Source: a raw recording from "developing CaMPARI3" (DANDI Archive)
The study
CaMPARI is a fluorescent calcium sensor that violet light converts permanently from green to red while calcium is high. Its fluorescence also dims reversibly on binding calcium, the opposite sign to GCaMP. Candidate variants were expressed in mice with viral vectors and compared by two-photon imaging of visual cortex.

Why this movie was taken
It is one recording of many in that comparison, not chosen for what it shows, and may be uneventful. Living mouse phpV12-4 (P60) expresses CaMPARI1 variant 12 after retro-orbital injection of a PHP.N-capsid virus; 80 µm deep by the recording's name, 950 nm excitation. Visual stimulation was given, but its type and timing are not stored. Left: fluorescence (darker when calcium rises). Right: same area, fall below each pixel's 85th percentile in noise units (white = dimming). The clip runs 0 to 59.6 s, 150 frames 0.4 s apart, each averaging 12 raw frames. It is a smoothed 172x172 px crop, enlarged 2-fold, placed using the authors' traces, not at random. Scale unknown; orientation may be altered. Motion and bleaching are uncorrected; flickering mottle is noise, and movement, bleaching, stray light or vessel shadows can also show.

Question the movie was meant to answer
Does the sensor's fluorescence change locally during the recording, and if so where, when and for how long?

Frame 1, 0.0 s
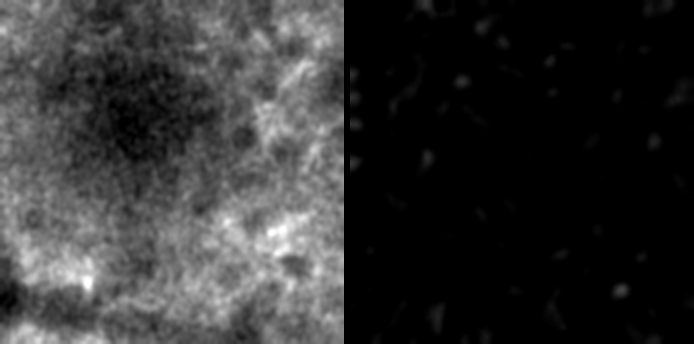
The tissue is superficial visual cortex in a living mouse, and at about 80 µm most of what fills it is probably layer 1 neuropil: interwoven apical dendrites, axons and synapses, with sparse cell bodies and small vessels. CaMPARI1 variant 12 labels this mesh, giving a grainy, nearly continuous signal with a few brighter strands that may be dendrites. Small round dark spots could be unlabelled cells, nuclei or capillaries in cross-section. The broad dark patch and the dark band at one edge are probably blood vessels or their shadows, since plasma and red cells carry no sensor and blood absorbs light; darkness in a single frame cannot be read as high calcium.

When visual drive makes neurons fire, calcium enters through voltage-gated channels and, at synapses, NMDA receptors. Calcium-bound sensor dims, then should recover as pumps and exchangers clear the calcium. The recording tests whether this variant reports such cycles in vivo, without needing violet photoconversion.

At the start, the network shows no coordinated calcium rise: the dimming map holds only faint, scattered specks, compatible with noise. That map is relative to each pixel's bright level over the clip, so low dimming here means near-baseline fluorescence, not proven silence.

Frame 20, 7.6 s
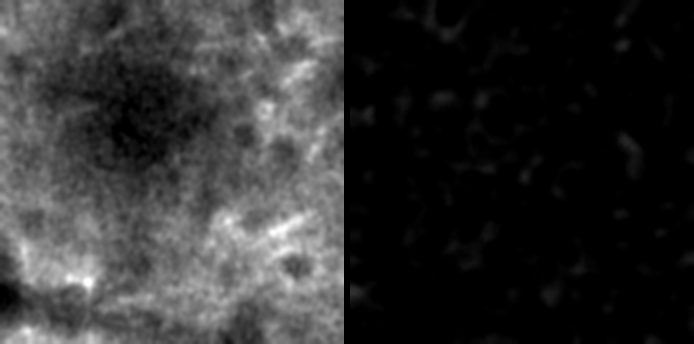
The cortical neuropil loses a little fluorescence as a whole over these 7.6 s, with no convincing local calcium response. The recorded signal first wavers by about 0.3%, then slides from about 5.6 s to 1% below its start. Calcium entering many axons and synapses together would dim the labelled mesh this way, but so would more blood absorbing light above it, bleaching or weaker excitation, so the cause is open. The bright strands and small dark profiles keep their places, which supports reading the profiles as unlabelled structures or capillaries rather than places where calcium is high.

Faint dimming specks become more numerous by the end, as expected when a slightly lower overall signal carries noise, and most appear in new places each time. One weak curved patch, at the rim of a small dark profile beside the strands, is visible toward the end. It could be a small calcium rise in a dendrite or axon. The tissue shows no measurable sideways shift that would explain it, but it is no stronger than noise elsewhere.

Sparse spiking or single-synapse calcium entry could still be occurring: neighbouring processes blend together here, and a small loss of fluorescence in one would be diluted by its quiet neighbours.

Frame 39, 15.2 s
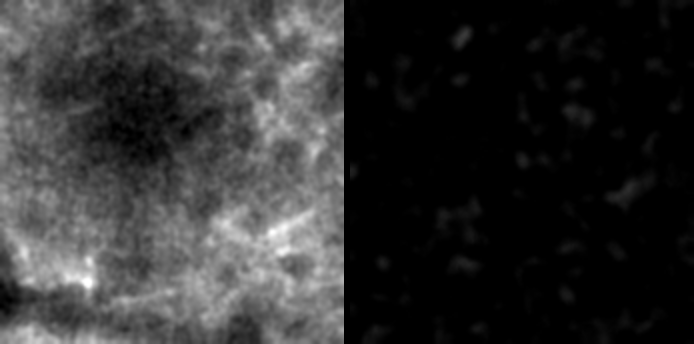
The superficial cortical neuropil rises and falls slightly as a whole, and still shows no sustained local calcium response. The recorded signal dips to about 1.6% below its starting level at 10.0 s and 1.5% at 12.8 to 13.6 s, recovering to about 1.0% below by 15.2 s. Dimming looks more widespread at those times because the entire labelled mesh is a little fainter. Shared calcium entry into many fine processes could do this, as could changing light absorption by blood or a change in excitation. The strand keeps its place and contrast through these dips, so tissue movement is not needed to explain them.

The weak candidate at the rim of the small dark profile has lost its curved shape by 8.8 s, and no patch settles there afterwards. A brief calcium rise cleared by pumps and exchangers could behave this way, but so could noise, and the lack of a clear repeat weakens the calcium reading. At 15.2 s a faint elongated patch lies in the neuropil between that profile and the strand. It needs to persist or recur before it counts as a process filling with calcium.

The strand itself does not fade progressively, so this probable dendrite gives no sign of a prolonged calcium rise.

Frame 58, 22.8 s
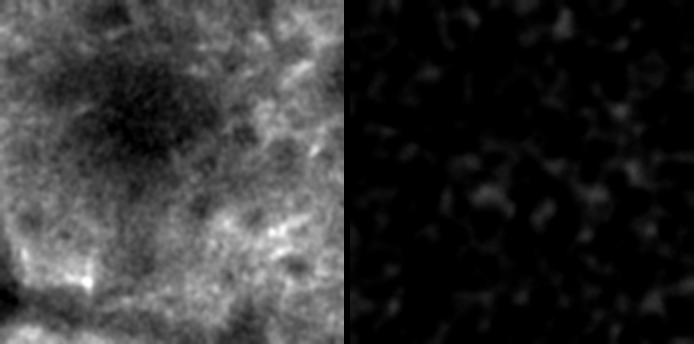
The superficial neuropil dims as a whole in two steps, with partial recovery after each, and no secure local calcium response stands out from these changes. The recorded signal falls by about 1.3% between 15.2 and 18.0 s, partly returns by 20.0 s, dips again to about 2.6% below its start at 21.2 to 21.6 s and eases by 22.8 s. The strands and dark profiles stay in place throughout, so sideways movement does not account for it. Neuropil calcium can be coherent over at least 200 µm of visual cortex [PMC5519560], and synchronous input would dim this sensor broadly. However, changing absorption by blood or excitation power would look much the same.

Two weak patches accompany the shared dimming. The elongated one between the small dark profile and the strand changes shape from 15.2 to about 17.6 s, then is gone by 19.2 s. A second, in neuropil at the margin of the broad dark area, is strongest at 21.6 to 22.0 s and fades by 22.8 s. Local synaptic activity could lower fluorescence at either place, but brief brightenings of similar size and length also occur, so both remain within what noise produces.

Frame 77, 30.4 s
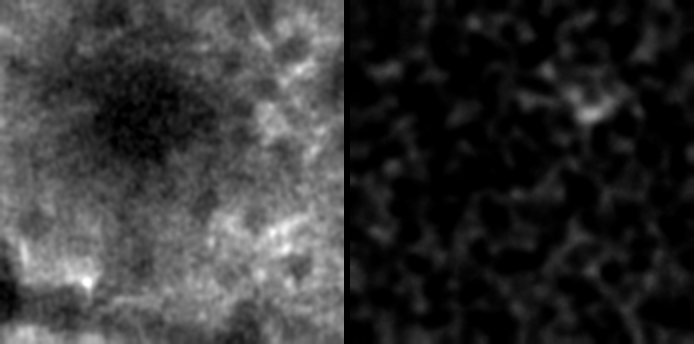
The superficial neuropil produces its strongest local dimming so far at the end of this interval, on top of a further small loss of fluorescence shared by the whole field. The patch seen at 22.8 s beside the broad dark area is gone by 24.0 s, which weakens its reading as sustained synaptic activity. The field as a whole is brighter at 23.6 s, dimmer from about 24.8 to 26.4 s, then steadies until it falls again by almost 1% between 28.8 and 30.4 s.

At 30.0 s a V-shaped patch emerges in neuropil between the broad dark area and the nearby bright processes, and by 30.4 s it has lost about 11% beyond the shared change. A smaller V at 29.2 s lies in a different place, so it is not an earlier stage of the same response. Calcium entering a branching dendrite or a cluster of synapses could dim the sensor this way. The surrounding strands and dark profiles keep their positions and contrast, so sideways displacement is an unlikely cause; a small local shift in depth is harder to exclude. Whether the patch recovers in place should help.

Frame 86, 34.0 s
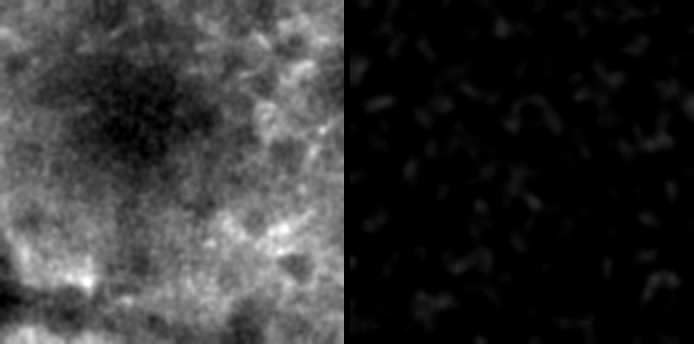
One small region of the superficial neuropil completes a dimming and recovery in about 2 s, the clearest local event so far and a time course compatible with calcium entering a small set of processes and then being cleared. The V-shaped patch is deepest at 30.8 s, about 11% below its surroundings' shared change, and is still nearly as deep at 31.2 s as a short oblique core. It weakens at 31.6 s and matches the rest of the field by 32.0 s. Any remnant after that is no larger than noise.

The patch is larger and stronger than the noise can readily explain, and no brightening rivals it. Nearby strands and dark profiles hold still, which argues against sideways movement, although a slight shift in depth or a passing change in light absorption remains possible. If calcium is the cause, the decay may partly reflect the sensor as well as pumps and exchangers: calcium unbinding is slow in the original CaMPARI1 [PMC6202339], though its rate in this variant is not given.

The rest of the neuropil recovers more slowly, from about 3.1% below its starting level at 30.4 s to 1.4% below at 34.0 s.

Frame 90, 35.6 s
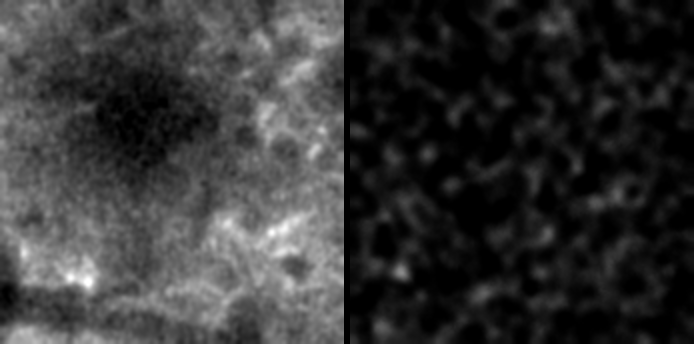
The superficial neuropil dims across the whole field, the fastest shared change so far and broader than a single active dendrite would produce. The recorded signal is at a local high at 34.0 and 34.4 s, begins to fall at 34.8 s and has dropped by about 2% by 35.6 s. The fall is larger in absolute terms where the neuropil is brighter, and the labelled structures keep their positions and sharpness. That rules out a large sideways shift and gives no sign that the plane has moved, although a small depth change could escape notice.

Visual or arousal-related input arriving on many axons and synapses could raise calcium this widely. Blood provides another explanation: in mouse visual cortex, even calcium-insensitive GFP loses fluorescence during grating stimuli, apparently because vessels absorb more light [PMC12119086]. Nothing here separates the two, or excludes a change in excitation.

Several weak patches hold their places over the last two frames, the strongest by the bright structure beside the dark vessel-like band, and another below the broad dark area at 34.8 and 35.2 s. The clip's smoothing can prolong noise that long. Recovery is not yet visible.

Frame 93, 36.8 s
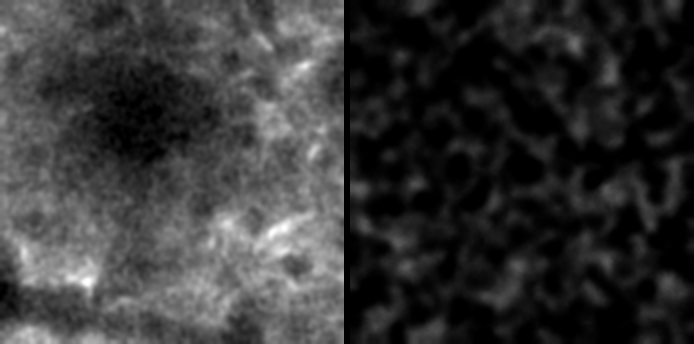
The superficial neuropil stays dimmed as a whole, reaching the bottom of this fall at about 36.0 to 36.4 s and only starting to recover by 36.8 s. The recorded signal is then about 3.6% below its starting level and 2.2% below its level at 34.0 s. A loss shared by the whole mesh could report prolonged, widespread calcium entry into axons and dendrites, but absorption by blood or weaker excitation remain equally open. The strands, dark profiles and vessel-like band keep their positions, so the changing dimming pattern does not come from the tissue sliding sideways.

Within the shared dimming, individual patches come and go. The one by the bright structure beside the vessel-like band peaks at 36.0 s, then weakens at 36.4 s and is faint by 36.8 s, while a V-shaped patch appears at 36.8 s near the bright processes on the opposite side of the broad dark area. Local calcium entry followed by clearance could produce either. However, the time smoothing spreads a noise peak over just over a second, and brightenings as large occur too. Neither patch stands out enough to be a response, and the new V has yet to persist.

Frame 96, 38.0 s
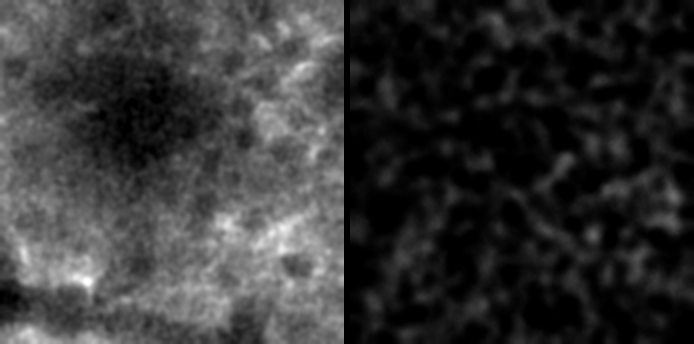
The superficial neuropil recovers slightly as a whole by 37.6 s, regaining about 0.4% of its signal, then dims again by 38.0 s. This pause is shared across the field, so it does not report one dendrite. It could be two waves of input to many processes, or two changes in blood absorption or excitation.

The V-shaped patch does not behave like one branching dendrite filling and clearing. Its two arms separate by 37.2 s; one fades into a faint ring at 37.6 s, while the other persists as a compact spot near the end of the strand until 38.0 s. About a second is what the time smoothing alone would give a noise peak, so local synaptic calcium entry is possible but not supported by the duration.

The strand loses about a tenth of its contrast by 38.0 s without measurably changing place. Calcium in that probable dendrite could dim it, but a similarly large excursion in the opposite direction occurred earlier, so this may be noise too.

A short oblique patch near the broad dark area appears at 37.6 s and strengthens at 38.0 s. It could be a process beginning to fill with calcium, but needs to persist and recover in place.

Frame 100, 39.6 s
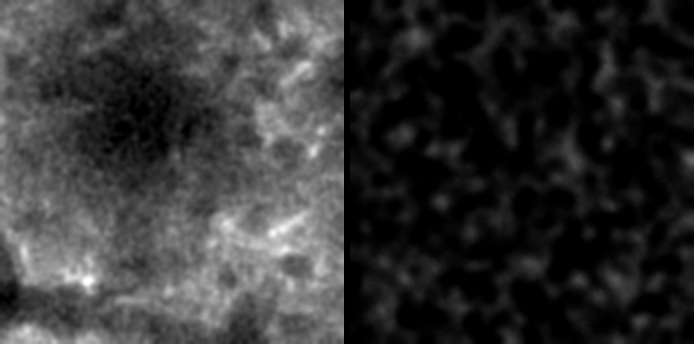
The superficial neuropil reaches a second low at 38.4 to 38.8 s, about 3.8% below its starting level, then begins to recover as a whole, regaining about 0.6% by 39.6 s. The two-step low since about 35.6 s means that the labelled mesh has been dim for some 4 s. Sustained input to many axons and dendrites could keep calcium high that long, but the time course also suits slow changes in blood volume or oxygenation above the imaging plane.

The oblique patch near the broad dark area lasts longer than most candidates. It keeps its slanted shape at 38.4 s, becomes a broader, less defined patch at 38.8 and 39.2 s, and thins at 39.6 s. Dimming has stayed near this site for about 2 s, long enough for calcium to enter a few processes and begin to clear. However, its centre and shape change, so one fixed dendrite filling and emptying is not established.

The compact spot near the end of the strand persists at 38.4 s, then shifts and fades. The strand's contrast is low at 38.4 s and partly returns by 39.6 s. It does not measurably move, so a change in its own fluorescence or noise explains this as well as a change in focus.

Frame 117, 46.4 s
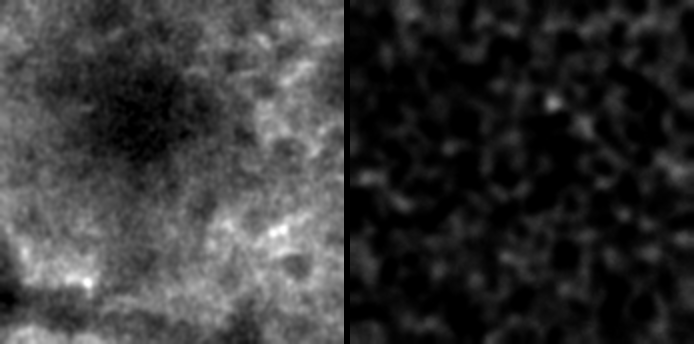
The superficial neuropil recovers as a whole to about 2.1% below its starting level at 41.6 to 42.0 s, drifts down over the next 3 s, then steps down to about 3.6% below by 46.4 s. The recovery shows that much of the earlier dimming was reversible, so bleaching cannot explain it alone. It cannot distinguish calcium clearance from a change in blood absorption or excitation. The strands and dark profiles keep their places throughout these swings.

Two small sites dim during the quieter spell. One, in neuropil near the bright strand, is clearest around 41 s. The other, beside a thin bright process at the edge of a round dark profile, dims at 43.2 and 44.0 s and is gone by 45.2 s. Brief calcium entry into a few synapses or a short piece of dendrite would fit, but brightenings of the same size and duration appear elsewhere in these seconds, so neither site is secure.

A compact spot beside the broad dark area emerges from 45.6 s and is strong at 46.4 s, as the shared dimming deepens. A small group of processes could be taking up calcium there, but its recovery is not yet visible.

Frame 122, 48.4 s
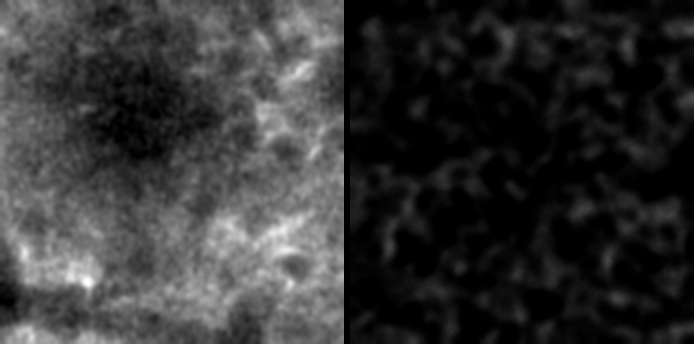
The superficial neuropil stays dim as a whole until about 47.6 s, then recovers by about half a percent by 48.4 s. The compact spot beside the broad dark area is deepest at 46.4 s, weakens in place through 46.8 and 47.2 s, is barely visible at 47.6 s and merges with its surroundings by 48.4 s. A fixed site falling quickly and fading over about 2 s is what calcium clearance from a few synapses or a short piece of dendrite could produce. The tissue is steady, so sideways displacement does not explain it. It is very small, however, and over a field this size and a minute this long, noise is expected to produce a few peaks as strong.

A patch near a thin process farther from the dark area also fades by 47.6 s, but it shifts and changes shape first, which fits noise on the falling and recovering background better than a process clearing calcium.

Another weak patch, between the dark area and a short bright process, appears at 47.6 s and fades by 48.4 s, too faint to establish local activity.

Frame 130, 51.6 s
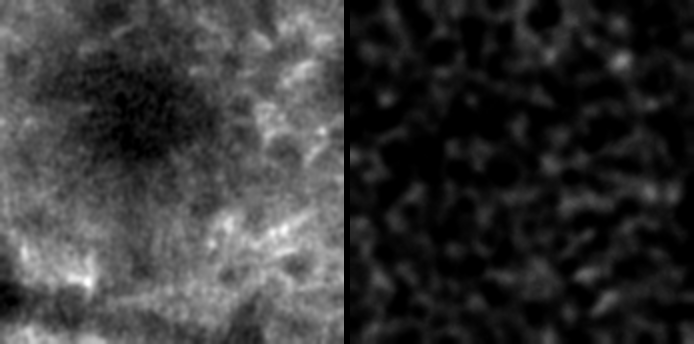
The superficial neuropil is relatively steady until 50.8 s, about 2.6% below its starting level, then dims as a whole by a further 1% by 51.6 s. As in the fall at 34.8 to 35.6 s, the whole labelled mesh participates, so widespread calcium entry, more light absorbed by blood or weaker excitation could each be responsible.

Within this new dimming, one compact site between two short bright processes is weak at 50.4 s, visible by 51.2 s and a little stronger at 51.6 s. An elongated group of weak patches, between a round dark profile and the bright strand, also roughly holds its place. A few synapses or a short dendritic segment taking up calcium could dim the sensor at such fixed spots, but the group is no stronger than noise and the compact site's recovery is not yet visible.

The largest sideways shift so far occurs around 51.6 s, yet it is only a small fraction of the finest resolved process. It could shade the sharpest borders slightly, including those beside the compact site, but would not dim the whole neuropil.

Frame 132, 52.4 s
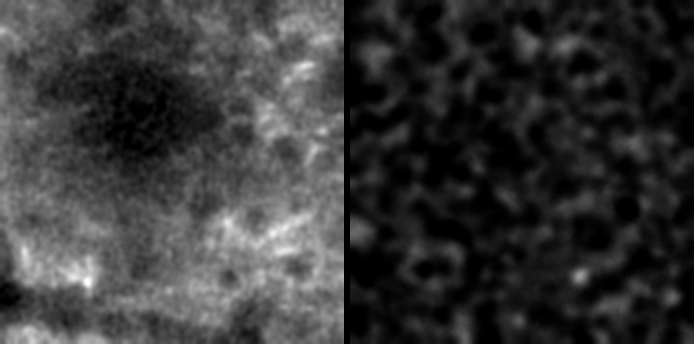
The superficial neuropil dims a little further as a whole, reaching about 4.0% below its starting level at 52.4 s, its lowest level so far. Broad synaptic input could be raising calcium across the labelled mesh, though blood absorption or excitation could also lower it. The slight sideways shift at 51.6 s is already reversing while the dimming deepens, so the two do not follow the same course.

The compact site between two short bright processes weakens in place at 52.0 s and is lost by 52.4 s. Its visible life of just over a second would suit brief calcium entry and clearance in a few synapses, but is also the length that smoothing gives a noise peak. The elongated group near the strand breaks up over the same time, with no fixed process clearing.

The brightest spot now lies on a small round dark profile, probably a capillary or unlabelled cell. An unlabelled profile should not itself report calcium, so labelled processes above or below it, slight defocus, or noise are the likelier sources. Two patches above the broad dark area persist from 52.0 s, without visible recovery yet.

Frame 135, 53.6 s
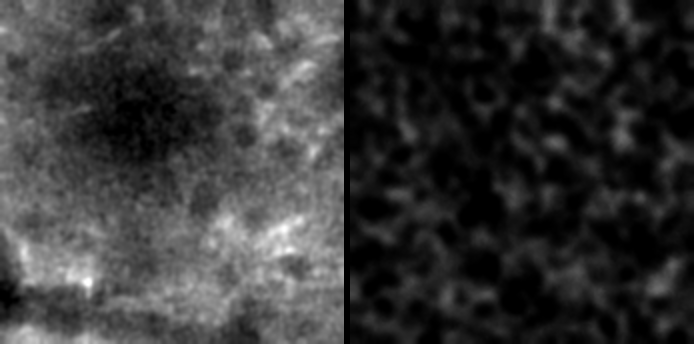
The superficial neuropil stays dimmed as a whole, near its lowest level so far, with almost no recovery by 53.6 s. A plateau of this kind could reflect prolonged input to many processes, but also a lasting change in light absorption, excitation or bleaching. The persistent strands, dark profiles and vessel-like band remain in place and at least as sharp as before, so a lasting loss of focus is not visible.

The bright spot on the small round dark profile holds at 52.8 s, weakens at 53.2 s and is nearly lost by 53.6 s. The profile lightens over the same frames, which is the same change seen directly in fluorescence and not separate evidence that it crosses the focal plane. Signal from labelled processes around a capillary or unlabelled cell could vary this way, as could noise.

One patch among the bright processes between two round dark profiles has stayed roughly in place since 52.4 s, and an elongated patch beside the dark profile beyond the strand strengthens from 53.2 s. Local synaptic calcium entry is possible at either site, but neither exceeds the usual fluctuations or has yet recovered.

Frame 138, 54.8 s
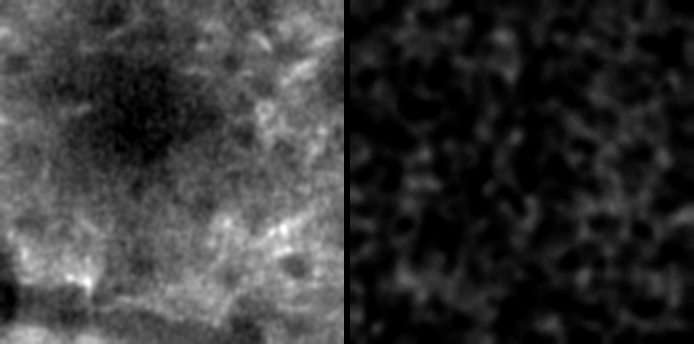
The superficial neuropil stays dimmed as a whole and recovers only about 0.2% by 54.8 s. The two sites left open at 53.6 s lose their compact form. The patch among the bright processes is a forked shape at 54.0 s, stretches into a slanted band at 54.4 s and dissolves into a diffuse mesh by 54.8 s. A fixed piece of dendrite clearing its calcium should fade in place; this changing outline fits noise across a dimmed field better. The elongated patch beyond the strand weakens at 54.0 s and is gone by 54.4 s, too briefly and weakly to identify calcium clearance.

The larger structures keep their positions and sharpness, so the rearrangement does not require a shift in tissue depth, although a very small one would escape notice.

A spot near a short bright process by the vessel-like edge holds until 54.8 s. That process looks fainter, as calcium entry would make it, but fluctuations also do this. Paired patches flanking the broad dark area persist from 54.4 s, away from sharp structures, but weakly and without visible recovery.

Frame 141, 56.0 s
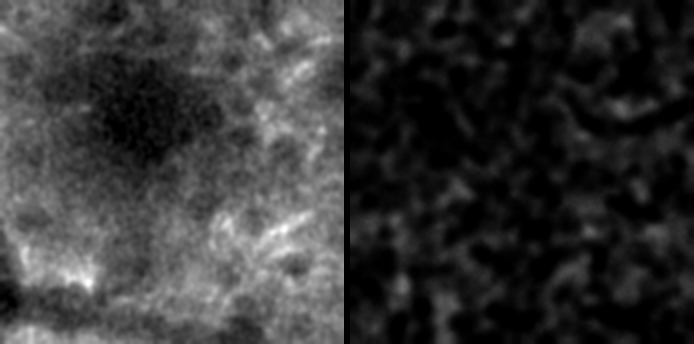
The superficial neuropil is nearly level as a whole: it brightens by about 0.2% at 55.2 s and changes by only 0.1% after that, so its persistent dimming of about 3.6% below the starting level outlasts the earlier reversible falls. Slow bleaching may contribute to this floor alongside calcium, blood or excitation.

The paired patches flanking the broad dark area weaken at 55.2 s and are lost by 55.6 s, so they lasted about a second. Brief synaptic calcium entry and clearance could do this, but so would time-smoothed noise.

From 55.6 s, a long curved stretch of neuropil below the upper bright strands stays undimmed, with thin ridges of dimming along its sides. Calcium entry would dim a process itself, and no matching vessel or process is distinct in the fluorescence, so the outline probably has no single anatomical source. Nearby, a short bright process fades as a broad patch covers it, which could be calcium entry or chance.

A small wedge-shaped patch below the broad dark area, away from sharp structures, strengthens in place by 56.0 s. It is a new candidate, with recovery still to be seen.

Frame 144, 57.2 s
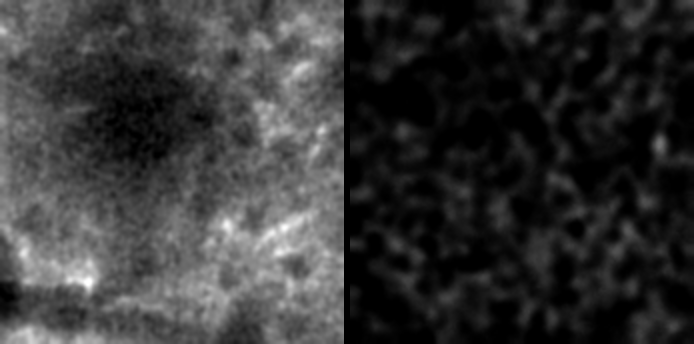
The superficial neuropil remains dimmed as a whole at a nearly constant level, with no new shared calcium-like fall. The wedge-shaped patch below the broad dark area is already faint at 56.4 s and indistinct by 56.8 s. Brief calcium entry and clearance there is possible, but so short and weak a change is equally compatible with noise. The undimmed curved stretch also breaks up by 56.8 s, as a chance arrangement would.

Between two bright processes, a spot is strongest at 56.4 s, stretches into a narrow chain at 56.8 s and is lost by 57.2 s. Calcium spreading along a fine process could do this, but no such process is resolved along the chain. The surrounding structures remain steady, so movement is not needed to explain it either.

A new compact spot starts weakly at 56.4 s and strengthens in place through 57.2 s, losing about 10% beyond the shared dimming. It borders a thin bright process, which remains visible and does not measurably move. Local calcium entry is therefore possible, but recovery has not been seen and upward fluctuations at the same site reach a similar size.

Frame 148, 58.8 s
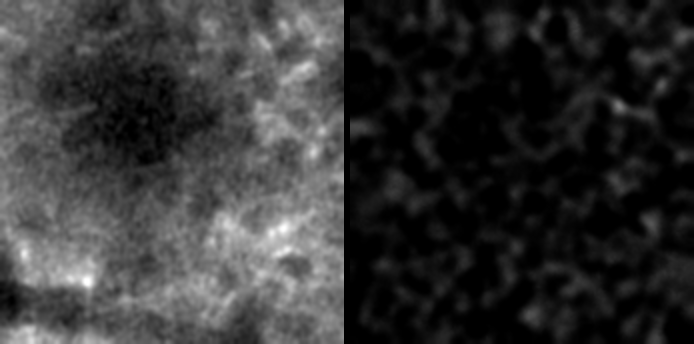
The superficial neuropil recovers slightly as a whole, from about 3.5% to 3.2% below its starting level, while one local candidate completes its course. The compact spot beside the thin bright process is still strong at 57.6 s, weakens at 58.0 s and is gone by 58.4 s. Dimming at one place for about 1.5 s, then recovery, would suit calcium entering a few synapses or a short piece of dendrite and being cleared. The process beside it stays put, so displacement is unlikely, but a single event this small and brief is also what smoothed noise produces.

As it fades, a thin curved ridge of dimming develops from 58.0 s near the margin of the broad dark area. The dark area does not grow beyond its usual fluctuation, so there is no evidence that a vessel's shadow is spreading. Local calcium or noise in the dimly lit neuropil could produce the ridge.

A brighter spot at the ridge's end grows a short arm by 58.8 s, and another weak patch covers the strand's far end. The strand's contrast is somewhat low, within its range so far, and neither site has recovered.

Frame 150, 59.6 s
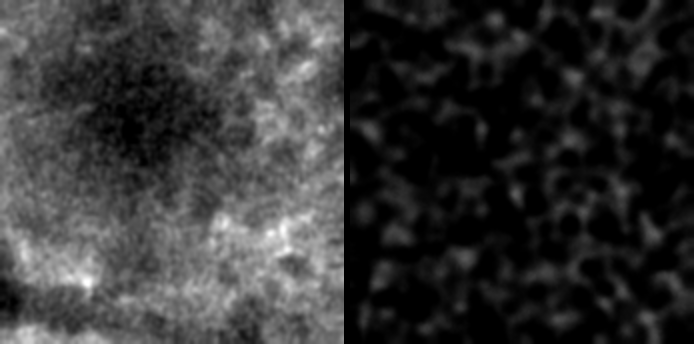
The superficial neuropil ends the recording about 3.1% below its starting level, with a very slow recovery continuing instead of a new spread of dimming. The final image is grainier because there are no later frames to smooth it with. The curved ridge at the margin of the broad dark area fades by 59.2 s and breaks up by 59.6 s, and the spot at its end weakens in place and is lost. Calcium clearance could produce that fading, but so could noise.

The weak patch at the strand's far end persists, and a small site below the dark area strengthens from 59.2 s; the clip ends before either recovers.

Over the minute, the labelled mesh rose and fell together by one or two percent over several seconds, while its structures stayed in place. Widespread calcium entry, blood absorption, excitation or slight defocus could each contribute. One local site, the V-shaped patch near 30.8 s, exceeded the noise; the other brief sites did not clearly do so. Without stimulus timing, this crop neither establishes a visual response nor shows that the neurons were silent.

